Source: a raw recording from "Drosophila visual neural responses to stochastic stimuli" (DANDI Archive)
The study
The authors image neurons of the motion-detection circuit in the optic lobe of living fruit flies during visual stimulation. They alter ion channel expression in single cell types to ask how the timing of excitatory and inhibitory inputs to the direction-selective T4 and T5 cells relates to speed tuning.

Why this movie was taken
It is one recording of many, collected to measure visual responses of individual cell types in control and manipulated flies. This is a control female (Tm3_GC6f, no manipulation listed). Tm3 neurons, excitatory medulla inputs to T4, carry GCaMP6f, which brightens as calcium rises. One panel: two-photon fluorescence (930 nm excitation) in grey. The clip covers 59.69 s in 195 frames, each averaging 4 raw frames; times assume the stated 13 Hz (a series header says 3 Hz, taken to be an error), so fast signals are blurred. The stimulus during this clip is not stored; horizontal stripes or uniform flicker are probably stray stimulus light. Frames appear already motion-corrected, which can leave black margins and jumps. Smoothed by 1 px, fixed contrast, enlarged 2x; bleaching not corrected. Scale not recorded; the view may be rotated or mirrored. No structures are labelled.

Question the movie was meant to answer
How does calcium in Tm3 neurons of a control fly vary over time and across the field during a visual-stimulus session?

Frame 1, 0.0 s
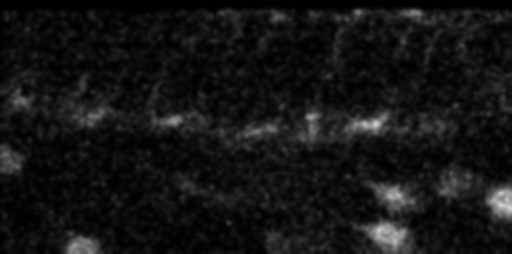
Tm3 neurons are columnar cells of the fly's medulla, with bodies in the outer cortex and a neurite that crosses the layered neuropil, branching at set depths before continuing to the lobula. From other work, Tm3 is an ON cell. Light hyperpolarizes the photoreceptor target L1, whose inhibitory glutamate output then falls, so Tm3 depolarizes. Calcium enters and Tm3 releases acetylcholine onto T4 dendrites in layer M10, where the timing of excitation relative to inhibition helps set direction selectivity and speed tuning. This control recording asks how Tm3 calcium varies during visual stimulation with its channels unaltered.

GCaMP6f outlines round cell bodies on one side of the field and, across a dim gap, a row of separate arbors, as expected of neighbouring columns. Thin neurites run from this row toward another band at the far edge. Because the row is the first arbor layer next to the cell bodies, it is probably the distal arbor near M1, with a deeper layer such as M5 at the edge, though the layers are unlabelled.

Some arbors and somata are clearly brighter than others, but one frame cannot separate higher calcium from stronger GCaMP expression or better focus, so this is only a starting level, not evidence of a response.

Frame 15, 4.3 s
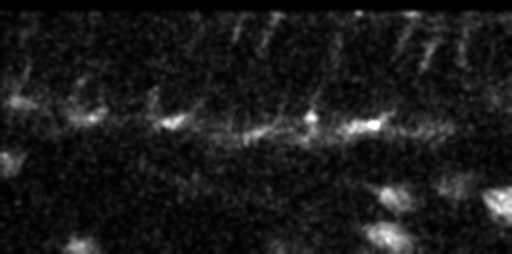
Tm3 arbors gain calcium over this interval, together along the whole distal row. They flicker upward in the first 1.5 s, then brighten between 2.2 and 2.5 s and stay raised through 4.3 s. The compact bright spot roughly doubles over its first half-second, and its broad neighbour and the other arbors reach about 1.6 to 1.8 times theirs. The neurites running toward the deeper band follow more weakly, reaching about one and a half times their starting level, so axonal calcium probably rises too.

The somata change by only about a tenth, so an overall shift in brightness is an unlikely cause. In many fly neurons, inputs and calcium channels are concentrated in the neuropil and a thin fibre isolates the cell body, so depolarization there could raise arbor calcium with little somatic change. GCaMP6f responds within a fraction of a second, so a rise kept up for nearly two seconds suggests maintained or repeated excitation, perhaps as L1 inhibition is relieved. A small focal shift could add to it, and without the stimulus record this cannot be called an ON response.

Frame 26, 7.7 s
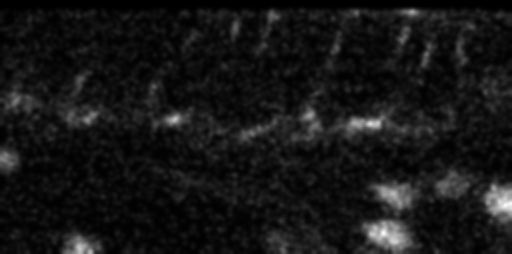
Tm3 arbors lose calcium late in this interval, ending the raised state seen earlier, while nearby cell bodies gain it late and hold it longer. The compact spot and its broad neighbour stay bright from 4.3 to 6.5 s, strongest near 4.9 s, then drop within about 0.6 s and remain lower at 7.7 s, as do the other arbors along the distal row. Near-simultaneous dimming across columns suggests that they lost a shared drive, rather than each cell adapting separately.

If the visual scene darkened, L1 would depolarize and its glutamate would inhibit Tm3 again, closing calcium channels while pumps clear calcium. That is a guess without the stimulus record, but GCaMP6f can decay this fast. Three somata beside the row brighten by about a fifth to a quarter near 6.2–6.8 s and fade only slowly, so field-wide dimming cannot explain the arbor fall. Probably calcium reaches the soma only after prolonged excitation and clears slowly from its larger volume. The neurites toward the deeper band also outlast the arbors, perhaps because axonal calcium clears later.

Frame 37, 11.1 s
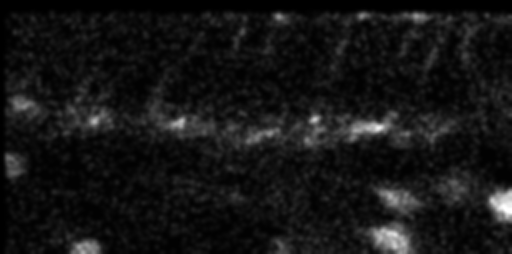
Tm3 arbors settle at low calcium and then begin a new rise shared across columns. The whole distal row dims further after 7.7 s, stays low between about 8.6 and 10.8 s, and is about one and a half times brighter at 11.1 s, in the strong arbors and the dim ones alike. A step within about a third of a second fits renewed depolarization opening calcium channels in many columns together, perhaps as L1's glutamatergic inhibition is lifted again.

The somata have faded to their earlier level, as expected if their late calcium load has been cleared. They and the neurites toward the deeper band do not brighten with the arbors, so a general gain in signal is unlikely. However, the rise is clear only at 11.1 s, when the tissue has also shifted, so a better-focused arbor layer remains possible. A repeating low-to-high cycle would suggest visual drive, but this second rise must first prove sustained.

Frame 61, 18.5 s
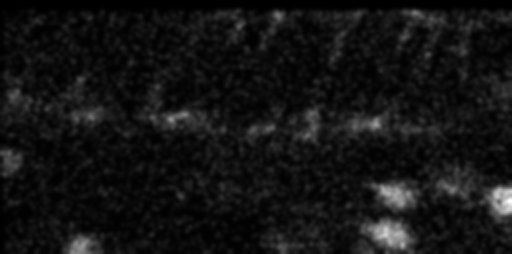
Tm3 arbors hold the calcium rise that began near 11 s for about six seconds, then lose it again. The row peaks at 12.9 s, eases near 14 s, recovers between 14.5 and 15.4 s, declines unevenly from then on and is back at its low level by 18.2 s. All the arbors take part, with the compact spot gaining most. Because the rise lasted through several small tissue shifts, better focus at 11.1 s is now a less likely explanation.

The somata beside the row brighten by roughly a seventh during this phase and remain so as the arbors start to fade near 17 s, before returning to baseline. That argues against general dimming and again fits a weaker, later somatic calcium signal. Neurites toward the deeper band also rise, by about 40%, and fall back by 18.5 s, so calcium probably changes along the axons too.

Two raised phases of about five and six seconds, each with internal peaks and followed by a fall, suggest slow shared visual drive, probably alternating relief and return of L1 inhibition. Two cycles without a stimulus record cannot confirm it.

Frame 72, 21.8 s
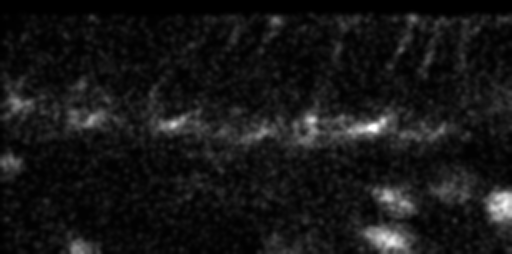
Tm3 arbors begin a third shared calcium rise after several seconds at a low level. From 18.5 to 20.6 s the distal row only flickers. By 21.2 s the broad arbor and the compact spot beside it brighten together, and by 21.8 s the broad arbor is stronger still, with neighbours along the row also raised. Low until 20.6 s and up within about 0.6 s, the arbors rise as quickly as they did near 11 s, which fits renewed calcium entry in many columns at once.

The nearby somata stay level or dim slightly, so general gain is unlikely. One soma changes shape as the tissue drifts, so focus may sharpen the arbors a little. Some neurites toward the deeper band are clearer at 21.8 s, but this is weak evidence for axonal calcium.

Rises near 2, 11 and 21 s, separated by low phases, strengthen the case for slow, roughly periodic drive, probably repeated relief from L1 glutamatergic inhibition, though intrinsic or network rhythms remain possible.

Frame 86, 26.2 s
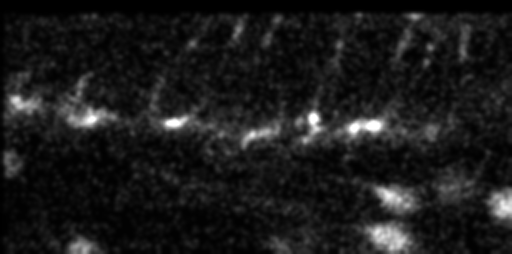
Tm3 arbors keep the third raised phase going at a reduced level, then gain calcium abruptly across many columns. The compact spot and the broad arbor beside it peak near 22.5 s and weaken after 23 s, but the row never returns to the low level of 18–20 s: it flickers at roughly one and a half times that level through 25.2 s, dips at 25.5 s, starts up at 25.8 s and surges at 26.2 s. The surge reaches most of the distal row, with the arbors farthest from the bright somata gaining most strongly and the one past the broad arbor least.

The partial decline suggests that drive waned, perhaps through adaptation, without ending. The surge within about 0.7 s fits strong shared depolarization, possibly a sudden further release from L1 inhibition. Three somata beside the row brighten with it by about 30% and the neurites toward the deeper band sharpen. Better focus could contribute, but the cells seem to be calcium-loaded throughout.

Because the arbors had not settled between, this surge is better read as a strong late burst within the third phase than as a new rise, so it does not count against a roughly ten-second drive.

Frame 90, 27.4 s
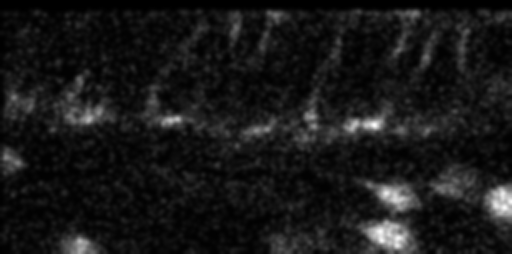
Tm3 arbors lose the calcium burst together within about a second, while their cell bodies stay loaded. Most of the distal row peaks at 26.5 s, stays bright at 26.8 s, dims clearly by 27.1 s and is weaker still at 27.4 s. At its height the burst triples the low-level signal in the arbors farthest from the bright somata, which gained less than the compact spot earlier, so the balance of drive across columns has changed. The two-lobed arbor near the somata remains the brightest as the row fades.

Three somata beside the row peak near 26.5 s at about one and a half times their low level and keep most of that gain at 27.4 s. Excitation this strong evidently raises somatic signal too, and calcium probably clears slowly there because the soma is large. The arbor fall fits calcium entry stopping while pumps clear the ion and GCaMP6f releases it. In other work Tm3 responds transiently to light steps [PMC6845231], so this may be a brief ON response, or L1 inhibition may have returned as the scene darkened. With the burst included, the third raised phase lasted about six seconds, like the second.

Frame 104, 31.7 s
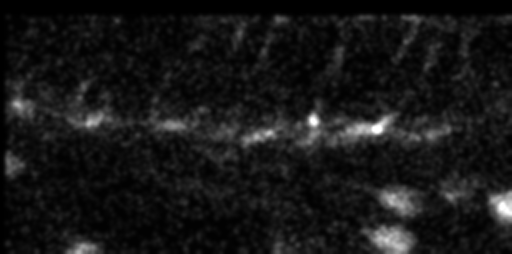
Tm3 arbors settle to low calcium, then begin another rise shared across columns. The distal row fades from 27.4 to 28.6 s and only flickers through 31.1 s. It starts up at 31.4 s, and by 31.7 s the compact spot and the adjacent two-lobed arbor are more than twice as bright as before, with neighbours in both directions along the row moderately raised. A jump within about 0.6 s fits many columns depolarizing together, probably as L1's glutamatergic inhibition lifts, with calcium channels opening faster than pumps clear the ion. The arbors that led the burst near 26 s now gain least, so expression alone does not set the order, and the local visual input probably differs.

The nearby somata lose most of their burst signal within about two seconds and brighten only slightly at 31.7 s, so general gain is unlikely. The tissue shifts at 31.7 s, which could sharpen the arbors, and the peak so far rests on one time point.

Onsets near 2, 11, 21 and now 31.5 s support a drive that repeats about every ten seconds.

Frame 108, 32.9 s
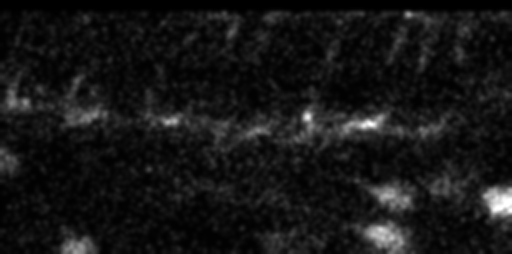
Tm3 arbors hold most of the calcium rise that began near 31.7 s, easing from its peak but not collapsing. The compact spot is brightest at 31.7 s, weaker by 32.0 s, and stays above its earlier low level through 32.9 s. The two-lobed arbor beside it stays bright throughout and dims only slightly, while several dimmer neighbours along the distal row fade a little. The rise therefore no longer rests on one time point.

Calcium entry probably continues close to balance with clearance, as expected if L1 inhibition stays low or is lifted repeatedly. The early easing could reflect adaptation after a strong onset, but it is small and uneven enough for tissue drift to contribute. The somata show no sustained change, again placing the signal mainly in the neuropil. The brief rise near 26 s was already fading about a second after it appeared, so this one so far looks more like the earlier sustained phases.

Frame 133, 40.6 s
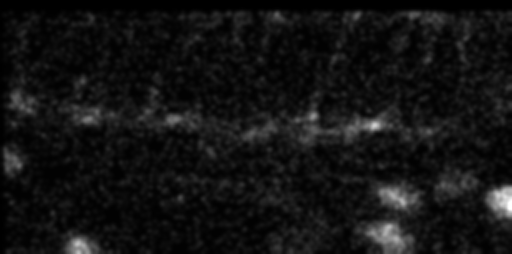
Tm3 arbors first strengthen the calcium rise, then lose it gradually. After a dip at 33.2 s the distal row rebounds at 33.5 s, and between 33.8 and 34.8 s the compact spot and the two-lobed arbor exceed their first peak, at about three and two and a half times their low level. Both then weaken unevenly from about 35 s and are low by 38.5 s, with the rest of the row. Arbors far from the somata gain less, so columns receive unequal drive.

A phase of five to six seconds needs continued or repeated calcium entry. Since Tm3 answers a steady light step only transiently in other work [PMC6845231], repeated ON transitions, each lifting L1 inhibition again, would explain the second peak better than one maintained light. The slow decline could be adaptation before the drive ends.

The somata beside the row are about 15% brighter through 37 s and fall with or after the arbors. Neurites toward the deeper band rise by some 60% near 34–35 s and return to baseline by 39 s, which fits axonal calcium better than drift.

This phase resembles the first two and supports a roughly ten-second cycle. The two-lobed arbor's slight brightening at 40.6 s is too small and local to count as a new shared rise.

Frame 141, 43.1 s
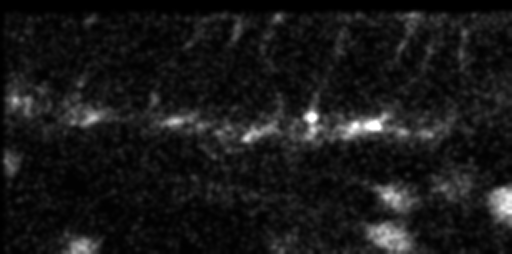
Tm3 arbors begin a fifth long-spaced calcium rise, which builds in steps this time. The distal row only flickers through 41.8 s, so the slight brightening of the two-lobed arbor at 40.6 s was indeed not a response. The compact spot and the two-lobed arbor then strengthen at 42.2 and 42.8 s, and by 43.1 s neighbours on both sides are also raised. Drive probably grows over about a second, perhaps as L1 inhibition lifts. The apparent lead of these two arbors could reflect stronger local input, but also higher GCaMP expression that makes a small rise visible sooner.

Most somata stay level. The one nearest the arbors gains a bright patch from 42.8 s, and the neurites toward the deeper band sharpen at 43.1 s. Axonal calcium may be rising too, but improved focus could contribute to the last step.

Onsets near 2, 11, 21, 31.5 and now 42–43 s strengthen the case for a roughly ten-second drive, more likely from the stimulus than from independent rhythms in each cell.

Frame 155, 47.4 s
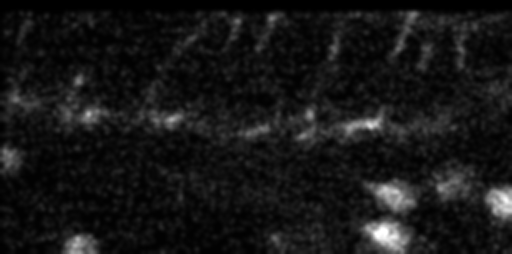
Tm3 arbors hold the calcium rise that began near 42 s unsteadily, release a strong late burst, and then lose it. The compact spot and the two-lobed arbor ease at 43.7 s, recover through 45.2 s and dip at 45.5–45.8 s. From 46.2 to 46.8 s the whole distal row surges to more than twice its low level, then drops to little above low by 47.4 s.

The burst closely resembles the one at 26.2–26.8 s, twenty seconds earlier: it again lifts the arbors farthest from the somata well above their usual gain and lasts under a second and a half. The neurites toward the deeper band double. Three somata beside the row rise by over 40%, peak near 47.1 s, slightly after the arbors, and remain raised at 47.4 s. A shared peak held over three time points, with a delayed somatic signal, fits real calcium entry better than a focal shift.

Strong synchronous excitation, perhaps a large release from L1 inhibition, would produce it, and its end would close calcium channels across the row. This phase, like most earlier ones, spans about five seconds. Bursts late in two phases suggest a recurring feature of the drive.

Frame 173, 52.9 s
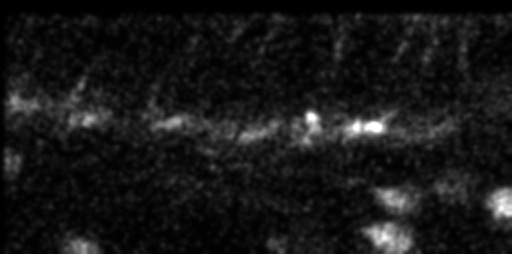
Tm3 arbors complete the calcium fall by 47.7–48 s, then begin a sixth rise of the roughly ten-second series. The compact spot and the two-lobed arbor are weakest near 49.2 s and stay low until 50.8 s, brighten together by 51.1 s, ease at 52.0–52.6 s and are strongest at 52.9 s. Excitation probably returns in pulses, perhaps as L1 inhibition is lifted repeatedly, since GCaMP6f decays fast enough to fall between them.

Neighbours along the distal row rise more modestly from their low, so the drive appears shared but unequal in effect, through local input, GCaMP level or focus. The nearby somata and the neurites toward the deeper band fade more slowly than the arbors after the burst near 46.5 s, reaching baseline about a second later, as expected if their calcium clears later. They hardly brighten when the arbors do, so this early part of the rise is mainly a calcium gain in the neuropil.

An onset near 51 s, about nine seconds after the last, still fits slow external drive, though its period is only approximate.

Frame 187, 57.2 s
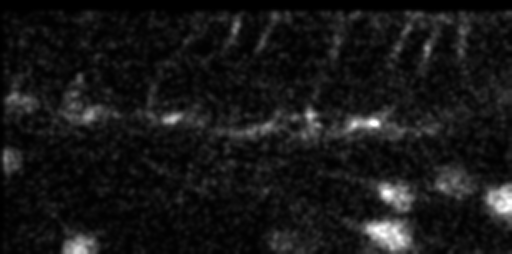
Tm3 arbors keep the sixth calcium rise going unevenly, with a fall and then a strong burst shared across columns. The compact spot and the two-lobed arbor fade from 52.9 to 54.2–54.5 s, then climb from 54.8 s with the whole distal row. The burst lasts about two seconds and has two peaks of similar strength, at 55.1 and 56.3 s, each roughly three times the low level in the two brightest arbors. The row then falls through 57.2 s. Spread across columns, it fits renewed common excitation in two pulses, probably as L1 inhibition lifts again, with pumps clearing calcium between them.

The somata beside the row brighten step by step to about 40% above their low level by 56.6 s and are still there at 57.2 s, when the arbors have fallen. The neurites toward the deeper band are also strong and outlast the arbors. Calcium therefore appears to build up in the soma during sustained excitation and to leave it late.

The phase has now lasted about six seconds, like earlier ones, and again ends with its strongest activity, as near 26 and 46 s.

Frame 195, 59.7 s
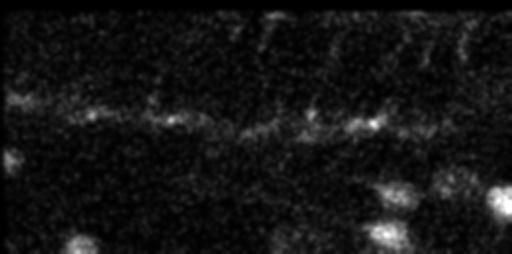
Tm3 arbors settle back to low calcium without another rebound, so the sixth raised phase has ended. The compact spot and the two-lobed arbor weaken unevenly from 57.2 s to a low at 58.8–59.4 s, and most of the distal row stays dim. An arbor farther along brightens only briefly at 58.2 s, and the slight gain at 59.7 s is no larger than this flicker. Shared excitation has probably ended, perhaps because L1 inhibition has returned, while pumps restore resting calcium.

Two of the somata beside the row and the neurites toward the deeper band fade later than the arbors, as after earlier bursts, which fits slower calcium clearance there better than focal drift.

Over the minute, Tm3 calcium changed most in the arbors, with weaker, later changes in axons and several cell bodies. Six raised phases of about five to six seconds, with onsets roughly ten seconds apart and strong late bursts in at least three, fit slow external drive. Other flies in this study, two controls among them, show nearly the same ten-second cycle, which makes independent internal rhythms unlikely. Only the stimulus record could show whether these are ON responses.

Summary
Tm3 neurons carry excitation through the medulla to T4. From other work, light relieves them of L1's glutamatergic inhibition, with GABA also contributing [PMC6845231], so calcium enters and they release acetylcholine [PMC5435463]. Here, Tm3 arbors in the row nearest the cell bodies, probably the distal layer near M1, moved between low and raised calcium together across columns. Raised phases began near 2, 11, 21, 31.5, 42 and 51 s and lasted about five to six seconds, with arbors typically at 1.5 to 2.5 times their low level. Strong bursts came late in three phases, at 26.2–26.8, 46.2–46.8 and 54.8–56.6 s, reaching two to three and a half times the low level. Onsets were often complete within about 0.6 s, as when many columns depolarize together. Falls near 7, 17, 27, 37, 47 and 57 s fit drive ending while pumps cleared calcium. Neurites toward the deeper band rose with the arbors and doubled in the bursts. Three somata beside the row rose less and later, by up to about half, and stayed raised for a second or two after the arbors fell. Repeated relief from L1 inhibition is a likely cause, but it was not observed.

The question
The movie answers this largely, apart from the cause. Over time, arbor calcium alternates between low states (18.5, 49.2 s) and raised states (31.7, 43.1 s) about every ten seconds, with several peaks inside each raised phase. The low level stays stable, so bleaching does not shape the pattern. Across the field, columns rise together but unequally, and the balance changes: the compact spot and the two-lobed arbor usually gain most, but in the bursts near 26 and 46 s the arbors far from the somata gain about as much or more. Brightest peaks are clipped by the display, so their size is a lower limit. Small tissue shifts add flicker. Without the stimulus record, the rises cannot be assigned to ON responses, and their timing depends on the assumed 13 Hz.

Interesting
1. Somata follow arbors weakly and late. They gain most after strong or prolonged activity, and their outline does not change, so focus is an unlikely cause. Probably the thin neurite attenuates the signal and the large soma clears calcium slowly; not every soma in view followed. I am fairly confident of the delay, less of its cause. Imaging arbor and soma of one cell together with a voltage indicator would test this.

2. The ten-second cycle is probably visual. Two other control flies cycle at about 9.8 and 10.2 s, and a fly with calcium-channel RNAi in Mi1 also at about 10.2 s, too similar for separate internal rhythms. Because Tm3 responds only transiently to a steady light step in other work [PMC6845231], five-second phases with several peaks suggest a changing pattern alternating with rest, rather than a simple flash. My confidence is high for external drive and low for its form. Aligning calcium to the stimulus would settle it.

3. The late bursts recruit a different set of columns from the rest of each phase. GCaMP expression alone cannot explain a changing order, so receptive-field position probably contributes; a burst-like change in behavioural state is also possible. My confidence is moderate. Mapping receptive fields and tracking movement would distinguish these.

